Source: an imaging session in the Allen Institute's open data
# Fast motion quiets a column of visual cortex, and cells near one depth report it best

In this mouse, a fast, high-contrast moving pattern left the upper layers of primary visual cortex about half as active as an empty grey screen did. About half of the neurons were pushed below their resting level and stayed there until the pattern went away.

About one neuron in twenty-five did the opposite and preferred the fast pattern. These cells were concentrated near 260 µm below the surface, where they were five times as common as in the plane just 40 µm above. The same depth gave the largest burst when a pattern first appeared, and it carried the best information about which way fast patterns moved. Depth also mattered when the mouse stirred: cells at 299 µm tended to become quieter, and cells at 340 µm more active.

## The circuit and the experiment

Primary visual cortex (V1) receives the retina's signals through the thalamus. In the textbook scheme they arrive mainly in layer 4 and pass up to layer 2/3, which sends them on to other cortical areas. Layer 1, at the surface, holds a few inhibitory cells among long-range inputs. Local inhibition decides how much of the incoming drive becomes firing.

The mouse was a four-month-old female whose neurons, excitatory and inhibitory alike, made the calcium indicator jGCaMP8s. The indicator was tethered to ribosomes, which concentrates it in cell bodies. A two-photon microscope followed 2,741 neurons in eight stacked planes, each 400 µm square, 9.5 times a second for an hour. The plane at 41 µm lies in layer 1, that at 88 µm at its lower border, and those from 137 to 220 µm in layer 2/3. Cells were densest at 299 µm, probably layer 4, which puts 260 µm near that layer's top. At 340 µm they were fewer and larger, perhaps the start of layer 5. No marker confirms these borders.

The mouse came from a learning study, but in this session it only watched. It saw 1,093 drifting gratings in eight directions, each for two seconds with one second of grey between. Two blocks varied contrast from 5 to 80% at a drift rate of 1 Hz. Two others varied drift rate from 1 to 15 Hz (25 to 375 degrees per second) at 80% contrast. There were also 27 blank trials and, midway, six minutes of grey. The mouse never ran. It sat still on its disc and occasionally shuffled.

The logged stimulus times ran 20 seconds ahead of the neural responses and were shifted to match, so latencies are approximate. The identity of each grating was inferred from its code number and the pattern of responses. Activity is given as ΔF/F, the percentage change in a cell's fluorescence from its baseline. Nearly all cells (95%) distinguished among the gratings, from 62% in layer 1 to essentially all at 260 µm and below.

## Fast gratings push half the cells below rest

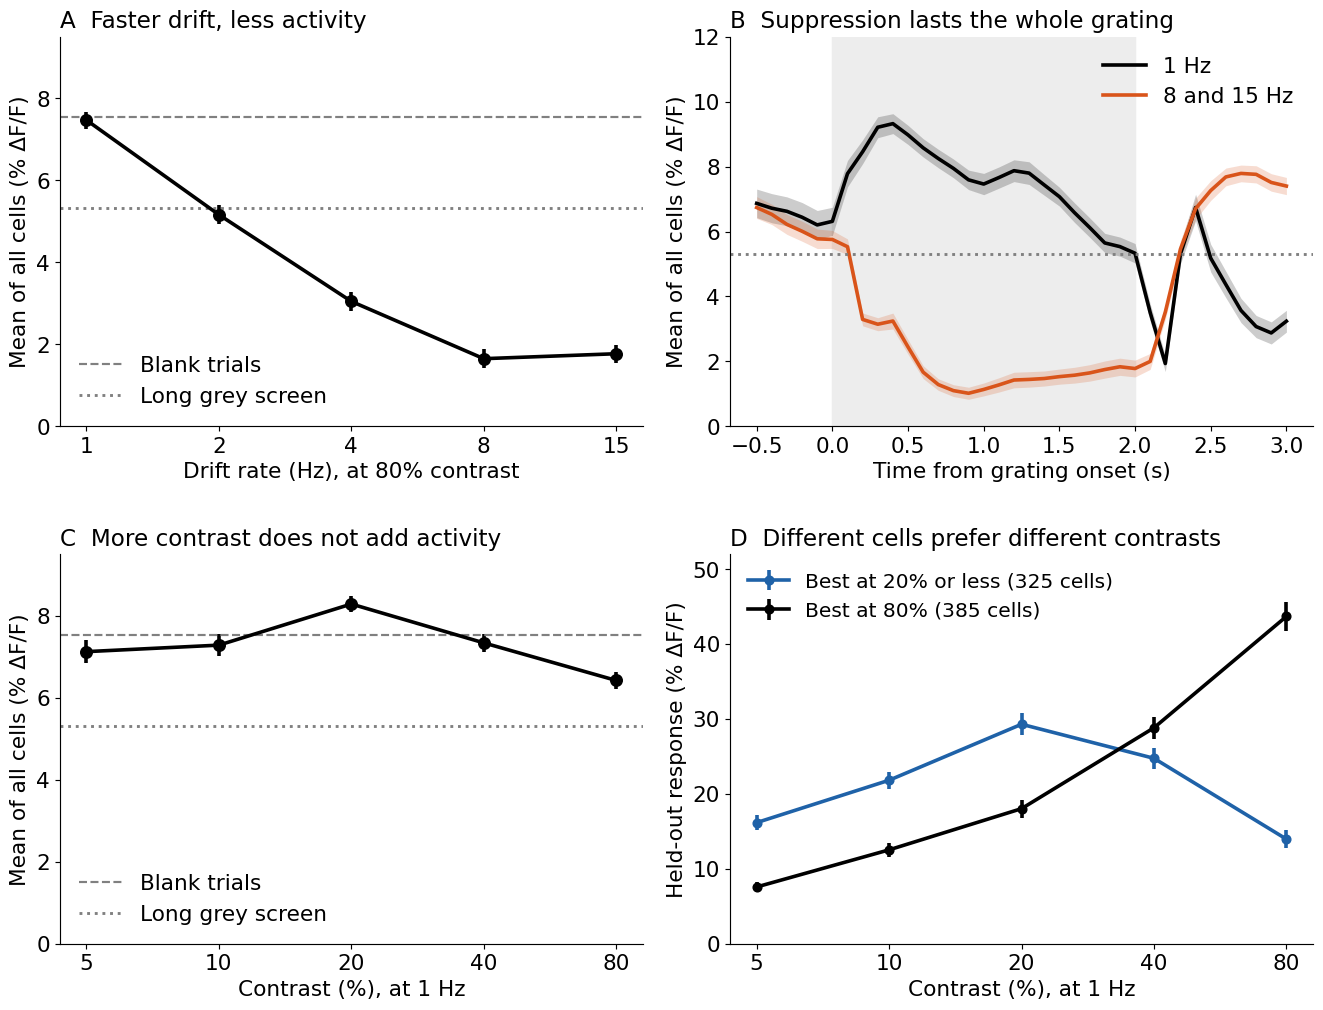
The column was far from silent on a grey screen. Its mean activity was 5.3% during the long grey period and 7.5% on blank trials. Gratings drifting at 1 Hz also gave 7.5%. Activity then fell to 5.2% at 2 Hz, 3.1% at 4 Hz and 1.7% at 8 and 15 Hz (panel A). Firing inferred from calcium events during these two fastest gratings was 50% of its level on the long grey screen.

Fast gratings, meaning 8 and 15 Hz, significantly suppressed 54% of cells relative to the long grey period and excited 13%. Suppression reached 33% of cells at 137 µm and 74% at 299 µm. It occurred for all eight directions. More than half of the fall was complete within 0.2 seconds, and it lasted for the whole grating (panel B). The cells recovered about 0.4 seconds after the grating ended.

The effect appeared in both halves of the session, and was as strong with the mouse still as with it moving. It was present in uncorrected fluorescence, and it began too quickly for a change in blood flow to be a likely cause. Its exact extent does depend on the comparison. Against blank trials, 46% of cells were suppressed. With all of the surrounding tissue's glow subtracted as well, 34% were suppressed and 9% excited.

Other work shows that mouse V1 prefers slower drift than its thalamic input, which peaks at 3–4 Hz (Camillo and colleagues, Frontiers in Neuroscience, 2020). A circuit that merely failed to follow fast input would stay at its resting level, however. This one fell below it. One plausible mechanism is that fast thalamic signals still recruit inhibitory cells after they have stopped driving most excitatory cells. A withdrawal of steady thalamic drive could also do it, and this recording cannot separate the two.

## A band near 260 µm specialises in fast motion

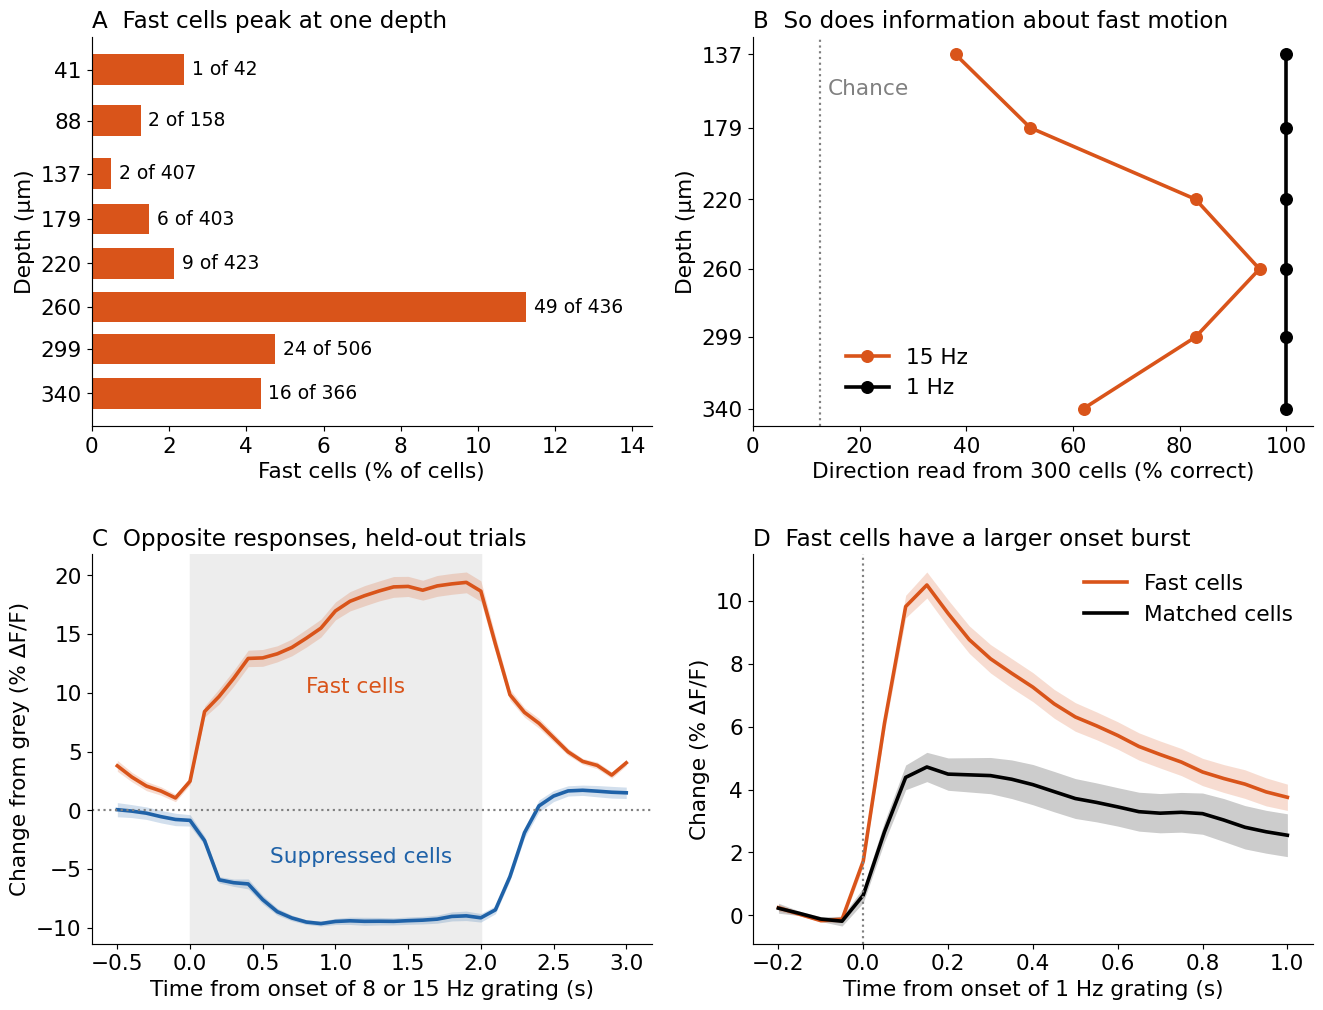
In all, 109 cells (4%) were significantly more active during fast gratings than during either grey or 1 Hz gratings. These "fast cells" made up 0.5% of cells at 137 µm, 2% at 220 µm, 11% at 260 µm, and 4–5% in the two deepest planes (panel A). Within the 260 µm plane they were scattered at random, and their cell bodies were of ordinary size.

Their preference was stable. Of 76 cells that qualified in the first half of the session, 75 again favoured fast gratings in the second half. Their signal kept climbing through most of the grating while the suppressed cells stayed down (panel C). The peak at 260 µm appeared in each half separately, in inferred firing, and with or without correction for surrounding tissue.

Information about fast motion peaked at the same depth, but more broadly (panel B). The direction of a single 15 Hz grating could be read from 300 cells with 95% accuracy at 260 µm, against a chance level of 12.5%. Accuracy was 83% in the planes on either side, 62% at 340 µm and 38% at 137 µm. At 1 Hz, all six well-populated planes gave essentially perfect accuracy, though with only 30 cells the upper planes lagged here too (74% at 137 µm, 97% at 260 µm).

The 109 fast cells alone gave 95% at 15 Hz, compared with 61% for as many other cells picked at random. But they had no monopoly: without them, the 260 µm plane still gave 93%. They seem to be the extreme end of a property shared by many cells at that depth.

Could the fast cells be the inhibitory neurons that silence the rest? Two observations argue against it. They were selective for orientation, with a median index of 0.58 on a scale from 0 to 1, against 0.48 for cells driven by slow gratings. Fast-spiking inhibitory cells in mouse V1 are usually broadly tuned. Also, on trials when fast cells responded more, the suppressed cells were more active too (correlation 0.31), although shared swings in brain state could mask an inhibitory link.

A better guess is that they are excitatory cells near the top of layer 4 with privileged access to a fast thalamic pathway. Responsiveness and selectivity are known to change over depth steps as small as 50 µm in mouse V1 (O'Herron and colleagues, eNeuro, 2020). A brief literature search found no report of such a band for fast motion.

## The same depth gives the largest opening burst

A high-contrast grating evoked a brief burst that peaked about 0.1 seconds after onset. For drift rates of 1 to 4 Hz, it averaged 3.6% at 260 µm, against 2.1% at 220 µm, 1.0% at 137 µm and 0.3% at 340 µm. In the contrast blocks the lead was smaller, 6.6% against about 5% in the neighbouring planes. The deepest cells reached their main peak later, at about 0.35 seconds.

Fast cells were prominent in the burst even for slow gratings, on trials that played no part in identifying them (panel D above). Within about 0.17 seconds of the onset of a 1 Hz grating, 65% of them had responded. Only 37% of comparison cells had, although these were matched for depth and for their best sustained response to slow gratings. The fast cells' burst was about twice as large and then faded.

An abrupt onset and a fast drift both change local brightness quickly, so one input sensitive to rapid change could explain both responses. The session does not show a signal climbing from layer to layer, however. The first rise reached half height within about 30 milliseconds across all depths, a spread too small to interpret here.

## Contrast changes which cells fire

Raising contrast sixteenfold added no activity to the column (first figure, panel C). The mean was 7.1% at 5% contrast, peaked at 8.3% at 20% contrast, and fell to 6.4% at 80%. No contrast significantly exceeded blank trials. Yet even at 5% contrast, the pattern across cells identified the direction on 79% of trials.

Different cells took over at different contrasts (first figure, panel D). Among 899 clearly driven cells, 43% responded best at 80% contrast and 36% at 20% or less. On separate trials, the low-contrast group gave a response of 30% at its preferred contrast and only 14% at the highest. Such cells were most common at 179 and 220 µm, where they made up 45–49% of driven cells, compared with 29% at 340 µm.

Activity also became concentrated in fewer cells. The most active 5% of cells carried 22% of inferred firing on grey and 20% at the lowest contrast. They carried 39% at the highest contrast and 49% during 8 Hz drift. This fits normalisation, in which inhibition grows with total drive, so that strongly driven cells gain at the expense of the rest.

## Faint gratings reveal a favoured direction

At 5–10% contrast, 1,244 cells had a significant preference among directions. Of these, 52% preferred one of three adjacent directions, and only 27% preferred one of the opposite three. If the Allen Institute's usual convention applies, the favoured set is centred on front-to-back motion. At 80% contrast the imbalance was gone, at 36% against 35%.

Millman and colleagues (eLife, 2020) found such a low-contrast bias in layer 2/3 pyramidal cells, but not in deeper layers. They linked it to VIP interneurons, which respond to faint front-to-back motion and are thought to release pyramidal cells from inhibition by somatostatin cells. In that study the VIP response was weak unless the mouse ran.

Here the bias was strong in a mouse that never ran, and it remained on completely still trials (56% against 26%). It was also just as strong in the two deepest planes (54% against 28%). Either modest VIP activity is enough, or the bias is already present in the input. It weakened over the hour, from 60% against 24% in the first contrast block to 46% against 30% in the second.

## Gratings break steady activity into shared pauses

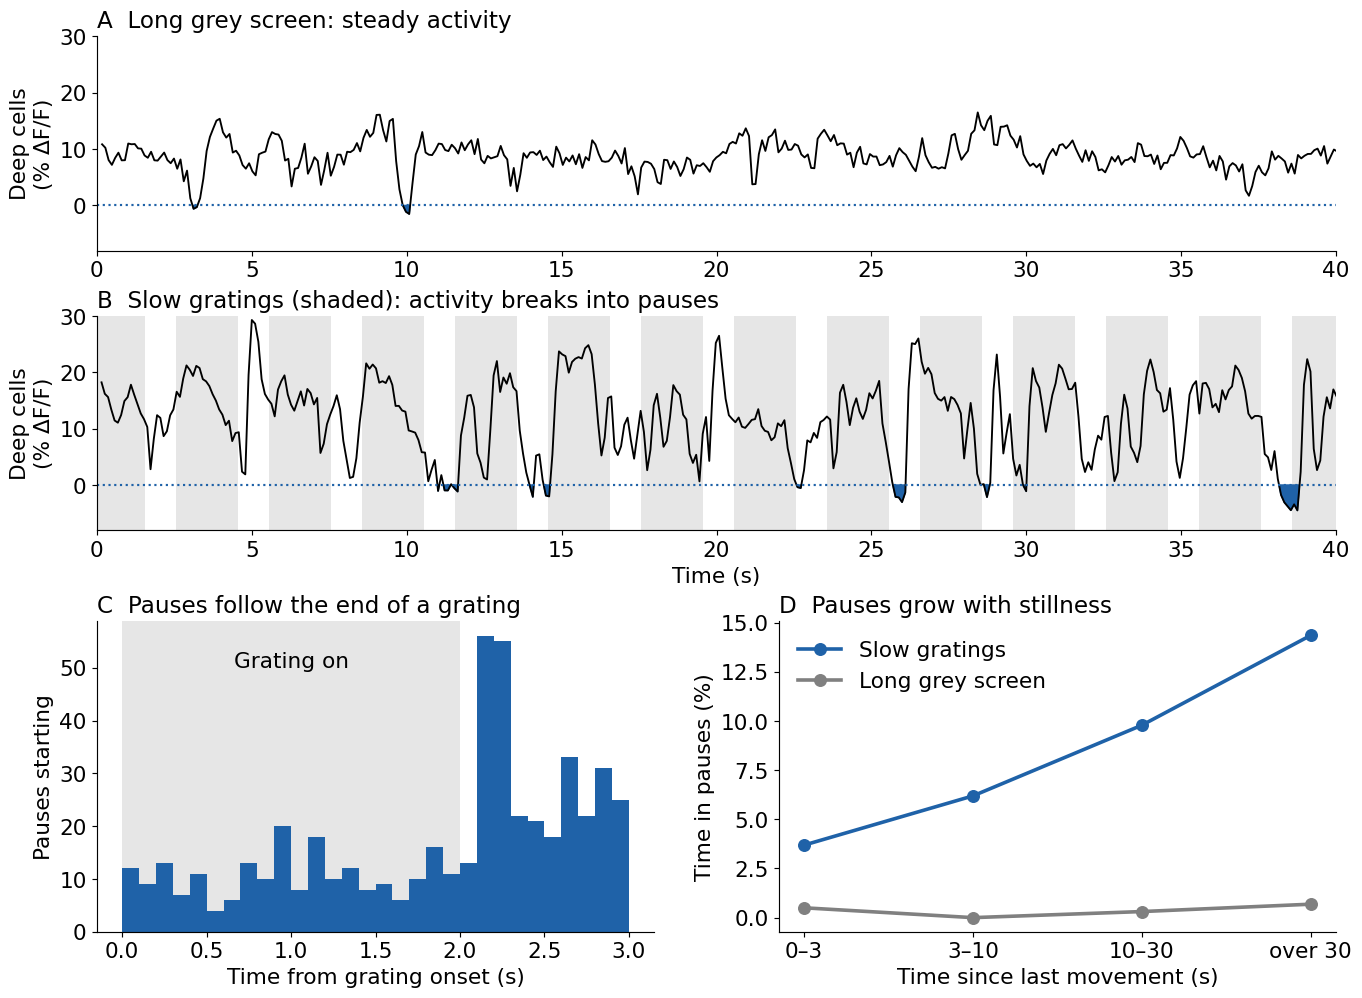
During the long grey period, the deep cells kept up a fairly steady level of activity (panel A). During the blocks of slow gratings, the column repeatedly dropped into brief pauses (panel B). A pause here is a moment when the mean of the two deepest planes fell below baseline, from a usual level of about 8% on grey. Pauses came 19 times a minute in these blocks and filled 10% of the time. On the long grey screen they came 1.4 times a minute and filled 0.4%.

The median pause lasted 0.2 seconds, and one in ten lasted longer than 0.7 seconds. Pauses spanned the layers. Cells at 137–220 µm, which played no part in defining them, dropped from 5.3% to 0.1%. The share of all cells with a calcium event in a given frame fell from 8.5% to 2.7%.

The end of a grating was the clearest trigger (panel C). Of the pauses, 22% began between 0.1 and 0.3 seconds after a grating vanished, about three times the share expected by chance. After a slow, high-contrast grating, average activity dipped at 0.2 seconds, rebounded at 0.4 seconds and sagged again. Pauses also occurred during faint gratings and blank trials, but seldom during strong slow gratings.

Stillness made them more likely (panel D). They filled 4% of the time just after a movement and 14% once the mouse had been still for over 30 seconds. Equally long stillness on the grey screen gave under 1%. A quiet animal and a run of gratings both seem to favour them, although the single grey period could have caught the mouse in a more alert state.

Pauses differed from the suppression by fast gratings in one telling way. Fast cells fell silent with everyone else during pauses, from 7.7% to 0.4%, whereas fast gratings drove them to 17%. Pauses therefore look like a general loss of drive, and fast gratings like a selective reshaping of it.

Visual stimuli are known to evoke 3–5 Hz oscillations that reduce responsiveness in awake mouse V1 (Einstein and colleagues, Journal of Neuroscience, 2017). Such rhythms have been tied to the loop between thalamus and cortex (Nestvogel and McCormick, Neuron, 2022). The pauses may be their calcium signature, but imaging at this rate cannot establish that.

## Small movements divide the column by depth

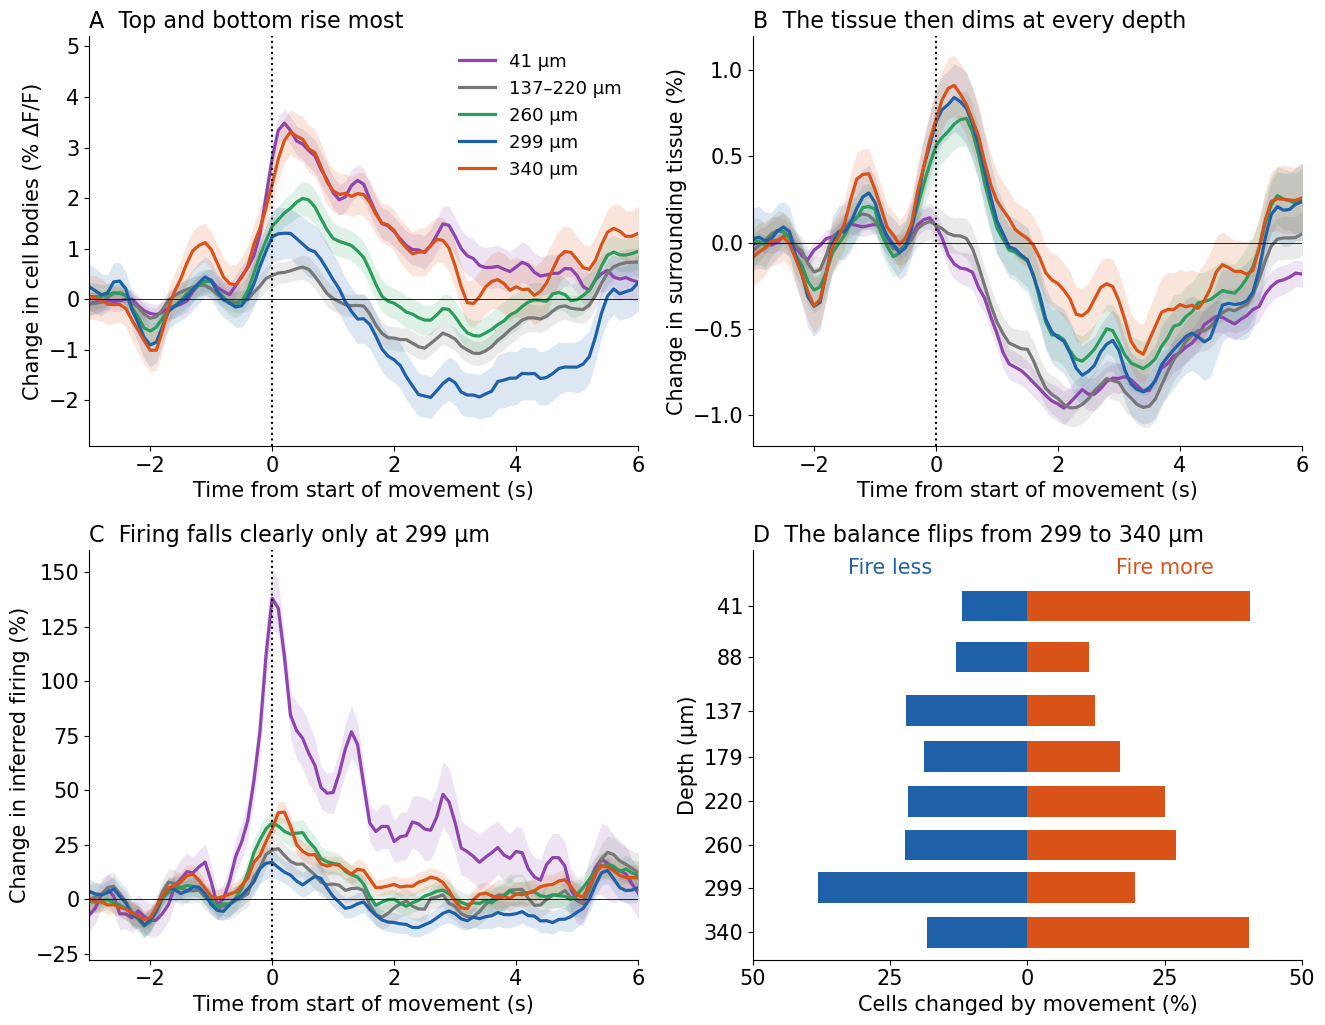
The mouse made 87 bouts of shuffling, typically 3.5 seconds long. In the first second of a bout, activity rose by about 3 percentage points in layer 1 and at 340 µm, beyond what the gratings explained, and by less in between (panel A). From 1.5 to 4 seconds, it was down by 0.8 points at 137–220 µm and by 1.5 points at 299 µm.

Part of that late dip is probably not neural. The tissue around the cells dimmed at every depth, by 0.8% even in layer 1 (panel B). At 137–220 µm the quietest cells dimmed at least as much as the busiest, and inferred firing did not measurably fall. Widening blood vessels are a likely cause, since they can shift two-photon signals by about this much (Yogesh and colleagues, eLife, 2025). Only at 299 µm did firing clearly fall, by 9%, while in layer 1 it stayed 30% up (panel C).

The reversal between the two deepest planes was sharp (panel D). At 299 µm, 38% of cells fired less around movement and 20% fired more. At 340 µm, 18% fired less and 40% more. Individual cells behaved similarly on grey and during gratings (correlation 0.70 across cells), which points to a lasting property of each cell, although brain motion cannot be fully excluded.

The top and bottom planes were scanned at the same instant, so signal could have leaked between them. But the rise in layer 1 was confined to particular cell bodies and absent from the tissue around them.

There was a faint warning before the mouse moved. Cells picked on half of the bouts were up by about 1 point on the other half, 0.2 to 0.7 seconds before the disc turned. Only about 1% of cells showed such a rise individually, and as many showed a fall. It could reflect arousal, or a change in posture that the disc did not register.

One guess is that an arousal signal excites layer 1 and the deepest cells directly. Layer 1 interneurons are known to give prolonged inhibition to pyramidal cell dendrites (Abs and colleagues, Neuron, 2018), but here they left no clear net drop in layer 2/3 firing.

## What this column does

In this quiet animal, the upper layers of V1 had substantial activity of their own, and vision mostly redistributed or reduced it. Slow gratings selected which cells fired while changing the total little. Fast gratings suppressed much of the column and left direction best represented near 260 µm.

All of this comes from one column in one mouse, with cell types unidentified and no measure of pupil size or eye position. The band rests on one plane and its two neighbours, and only one stripe width was shown, so a preference for speed cannot be separated from a preference for rapid flicker. The clearest prediction for other mice is that cells preferring 8–15 Hz will again peak near the top of layer 4.

